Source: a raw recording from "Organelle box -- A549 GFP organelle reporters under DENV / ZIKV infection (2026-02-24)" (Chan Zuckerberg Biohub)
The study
Live A549 human lung adenocarcinoma cells, each well carrying one GFP-tagged organelle marker, were imaged in 3D on a spinning-disk confocal with dengue virus, with Zika virus, or uninfected (two replicate wells). The collection allows organelles and cell shape to be compared across these conditions.

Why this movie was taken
It is one of nine fields from Zika well D6 with the PEX3 marker; it was not chosen for what it shows. Left panel: GFP-PEX3, marking peroxisomes, as the archive's maximum projection, which may not span the whole cell depth; gamma 0.7, fixed contrast, and the brightest parts can saturate. Right panel: the same field in label-free phase, reconstructed from brightfield, one plane. Scale 0.352 µm per pixel. There are only four frames, at 0, 6, 12 and 18 h after the first; filming began a few hours after virus was added, exact delay and dose not given. No channel reports which cells are infected, and the virtual-stain channels are not shown. Cells can move, divide or detach unseen between frames. Bleaching, drift and focus are not corrected. Fields of one well may overlap and are not independent replicates.

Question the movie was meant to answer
In a Zika-exposed well, do the number, brightness or distribution of peroxisomes, or the shape and number of cells, change over 18 h, and does any change differ from uninfected wells?

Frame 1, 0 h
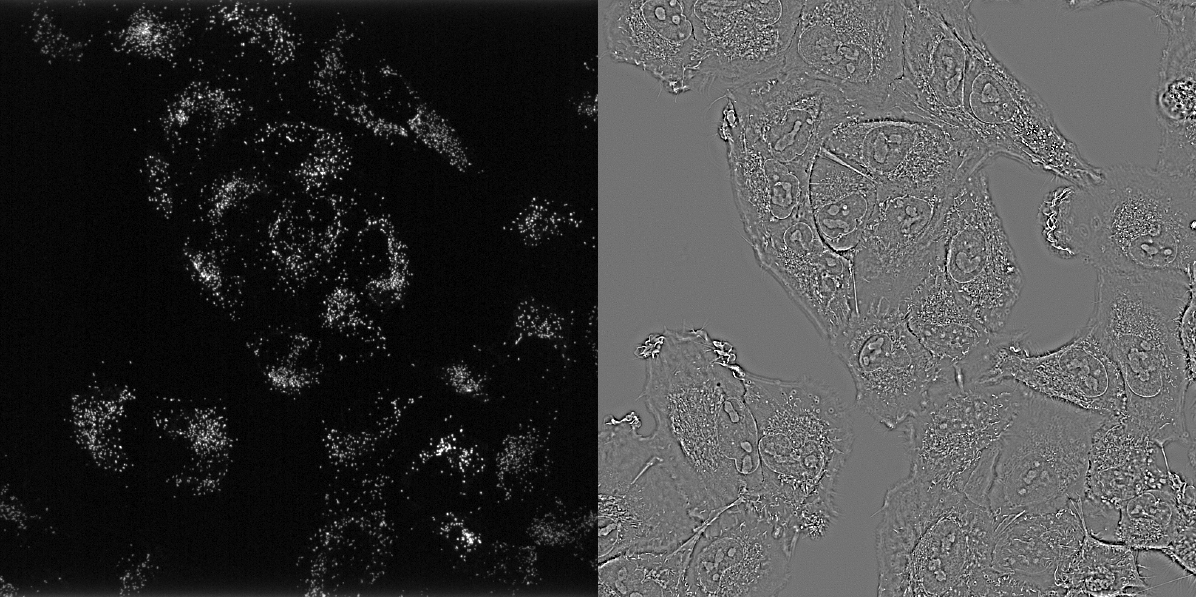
These A549 lung epithelial cells maintain peroxisomes, small single-membrane organelles that oxidise very-long-chain fatty acids, make ether-lipid precursors and handle hydrogen peroxide. PEX3 sits in the peroxisomal membrane, where it docks PEX19 carrying newly made membrane proteins, so GFP-PEX3 outlines the population. In other work, peroxisomes also carry MAVS, which helps trigger interferon responses, and flavivirus capsid proteins bind PEX19 and can lower peroxisome number. The experiment therefore asks whether Zika exposure thins, dims or rearranges this population, and whether cells round up or are lost.

At this first time point, already hours after virus was added, the population looks intact: most cells hold many separate puncta, as expected for peroxisomes. Many cells gather them on one side of the nucleus, probably through microtubule-based positioning near the centrosome, while others ring the nucleus or spread them through the cytoplasm. A few cells in the crowded group carry brighter, coarser clusters, perhaps from higher transgene expression or tighter packing.

Most cells are flat and attached in islands, with clear nuclei and nucleoli and ruffled free edges; one compact, granular cell could be dividing or dying. Widespread cytopathic damage is absent, but infection status is unknown, so this is a starting reference rather than an uninfected baseline.

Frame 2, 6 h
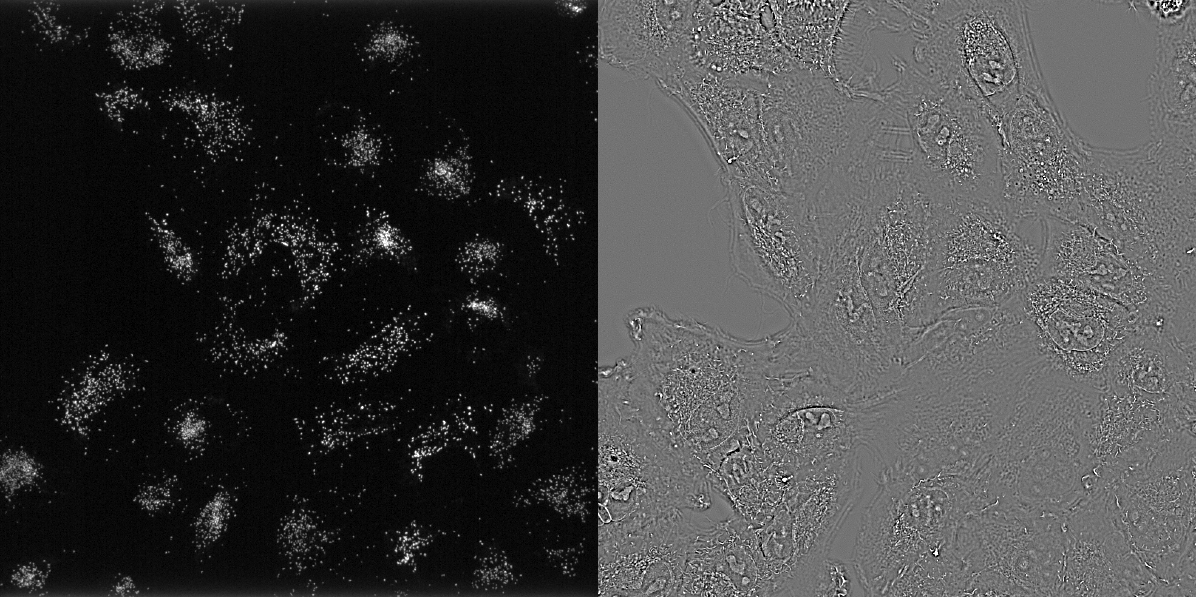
The A549 cells are migrating and spreading, and their islands are joining into a broader sheet. Cells now occupy much of the space that separated the central group from its neighbours, although open areas remain along the outer margins. Lamellipodia probably drive this by actin assembly and new adhesions, and broad, thin cytoplasm now links many cells. Spreading of this kind is ordinary A549 behaviour and argues against widespread early cytopathic damage; a rounded cell at the upper edge could be dividing or dying.

The peroxisome population persists as abundant, separate puncta, with no obvious fieldwide loss, dimming or shift of PEX3 into diffuse signal. Its arrangement varies: some cells hold tight juxtanuclear clusters, while others space puncta around the nucleus or along an elongated body. Cell shape and microtubule transport probably account for much of this, but the cells moved too far in 6 h to match most individuals. A modest or infected-cell-only effect of Zika therefore remains possible.

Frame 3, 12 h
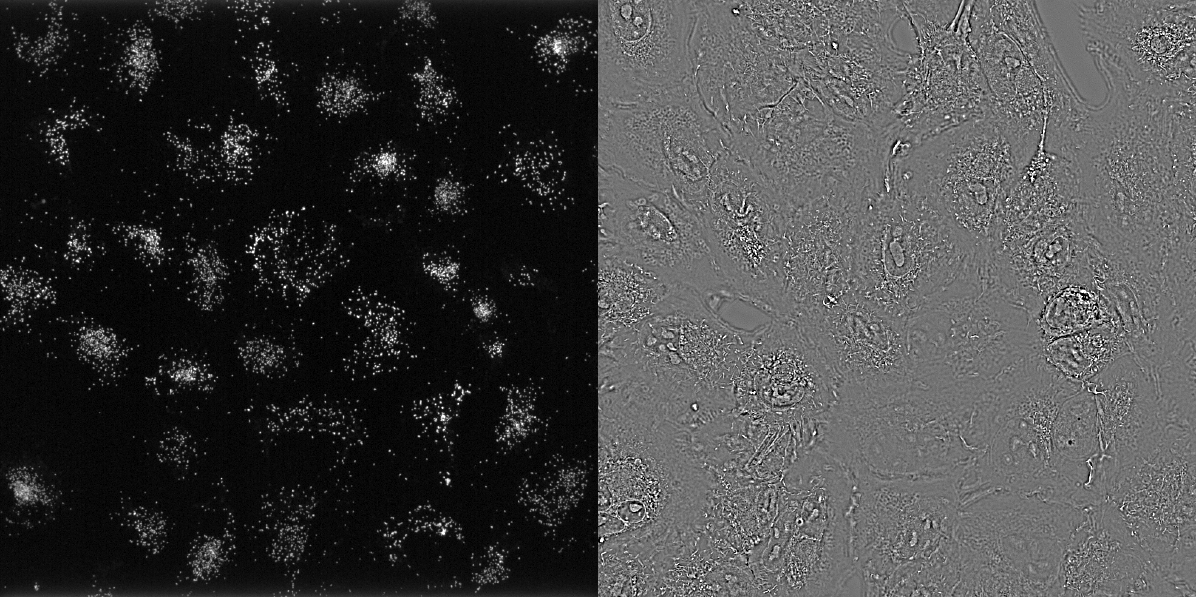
The A549 cells have closed most of the remaining space and now form a nearly continuous sheet. The large open areas beside the central group are filled, leaving a small gap on one side and a free margin at the upper edge. Migration and spreading probably did much of this. PEX3-marked territories also look somewhat more numerous, so division or cells moving in may have contributed. Two small, compact cells lie side by side, each with its own tight peroxisome cluster. They could be recent daughters that inherited part of a shared population, though no division was caught and early shrinkage from stress is possible.

Peroxisomes remain discrete and abundant, with no clear fieldwide dimming or diffuse PEX3. One large central cell spreads its puncta broadly around the nucleus, while neighbours keep dense juxtanuclear clusters, a variety already present earlier. By 12 h, then, Zika exposure has caused no obvious widespread peroxisome or cell loss here, but subtle or infected-cell-only effects cannot be excluded without counts, infection status and the uninfected wells.

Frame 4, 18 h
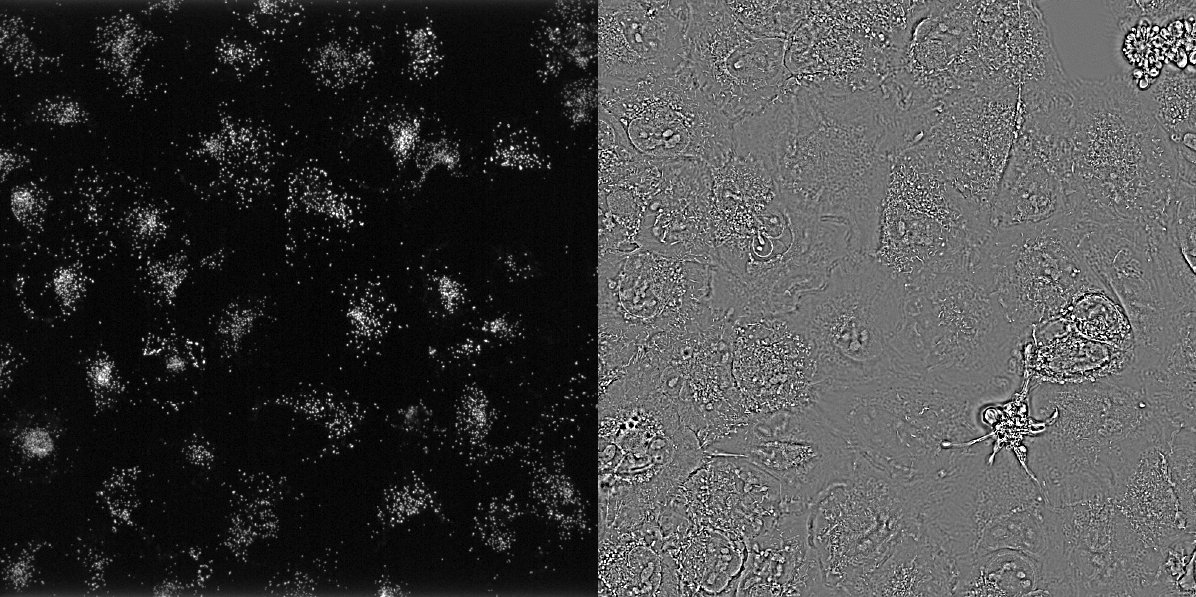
A few A549 cells now look as though they are dying, while the sheet around them stays flat, attached and nearly continuous. At the upper margin, a cell or cell cluster has become a mass of round blebs, as in apoptosis, where actomyosin contraction pushes the membrane outward. Another cell, right of centre, has shrunk to a dense body with spiky processes, probably retraction fibres, and only dim, sparse PEX3 lies over it. In other work, Zika drove A549 cells into apoptosis, with shrinkage and blebbing, when the RNA sensor RIG-I was removed, while wild-type cells given a low dose survived for days (PMC7349056). Similarly blebbing or shrunken cells appear at this time in two other fields of this Zika well and are scarce in three uninfected fields. That makes crowding or imaging stress alone less likely, although one well cannot settle the cause.

The compact pair from 12 h, if these are the same cells, covers more area but has not flattened. The two stay sharply bordered, one still with a tight peroxisome cluster and the other with scattered puncta. They may be daughters, but stress is now at least as plausible. In a cell at the lower left, several rounded compartments containing nucleoli are probably nuclei or nuclear lobes. They surround a dense ball of peroxisomes about 11 µm wide, with a few small dark vacuoles or droplets beside it. Zika packs ER into a dense zone beside the nucleus in other cells (PMC7708840), but nothing here reports ER or virus.

Elsewhere peroxisomes remain abundant and discrete, in clusters, rings or rows, without fieldwide loss. Attributing the deaths to Zika still requires infection status and more wells.

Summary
A549 cells maintain peroxisomes by importing membrane proteins through PEX3 and PEX19, by growth and division of the organelles, and by turnover. Transport along microtubules helps set where they lie. At 0 h, cells sat in separate islands with abundant, discrete PEX3 puncta, and two neighbours carried brighter, coarser clusters. By 6 h the islands were merging, probably through lamellipodial spreading, and by 12 h they formed a nearly continuous sheet, with cell-free area falling from about 20% to under 1%. PEX3-marked territories rose from roughly 35 to 42, so cell number may have risen by division or migration into the field.

Peroxisomes stayed punctate throughout, in tight juxtanuclear clusters, rings or scattered arrays, and this variety was present from the start. At 18 h most of the sheet remained flat and attached, but one cell or cluster was a mass of blebs and another had shrunk to a spiky remnant. A compact pair seen at 12 h covered more area, if these are the same cells, but stayed sharply bordered instead of flattening. Few cells therefore showed damage, and no signal in this movie ties that damage to infection.

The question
The movie, with other fields of the dataset, answers this partly. Peroxisomes are not lost across the field: detected puncta rose by about a third over 18 h, as the sheet filled in, without dimming or an obvious shift of PEX3 into diffuse signal. Two other fields of this Zika well gained about 10 and 40%, and three fields from two uninfected wells gained about 30 to 60%. These ranges overlap, so no clear Zika effect on number appears. Puncta contrast rose slightly in the Zika fields and fell slightly in the uninfected ones, which is too small a difference to interpret without controlling focus and bleaching. Distribution varies among cells without a consistent trend by eye.

Cell spreading and closure of the sheet look alike in uninfected fields. Damage does differ at 18 h: blebbing, shrunken or sharply bordered cells recur in all three Zika fields, where strongly contrasted cell material covers about ten times the area seen in the three uninfected fields. The Zika fields come from one well, so a well effect remains possible. Without infection status, infected-cell-only changes in peroxisomes could also be hidden, and they need per-cell counts with projection depth controlled.

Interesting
1. At 18 h, the lower-left cell holds a dense ball of peroxisomes ringed by compartments that look like nuclei or nuclear lobes. A cluster at nearly the same place was looser at 6 h and tighter at 12 h. Virus-driven ER remodelling beside the nucleus, reported in other cells (PMC7708840), could crowd its peroxisomes, but a multinucleate cell gathering them around its centrosomes could look the same. Confidence in a viral link is low. Test with Zika envelope or NS3 staining, ER, nuclear and centrosome markers, and 3D stacks.

2. At 12 h, the two compact cells carry clusters of unequal size, roughly 2 to 1 in PEX3 signal, and together about match the one cell seen at that site at 6 h. If they are daughters, peroxisomes may be partitioned unequally. Their failure to flatten by 18 h leaves stress open. Confidence is low to moderate that they are daughters and low for unequal inheritance. Test by imaging every 5–10 min through mitosis and counting puncta in 3D.

3. At 18 h, the shrunken remnant has only dim, sparse PEX3, whereas many puncta overlie the blebbing mass. Dying cells may lose peroxisomes differently, or the puncta may belong to neighbours. Confidence is low. Test with caspase and membrane-integrity reporters, a peroxisomal matrix marker and 3D segmentation, in infected and uninfected wells.

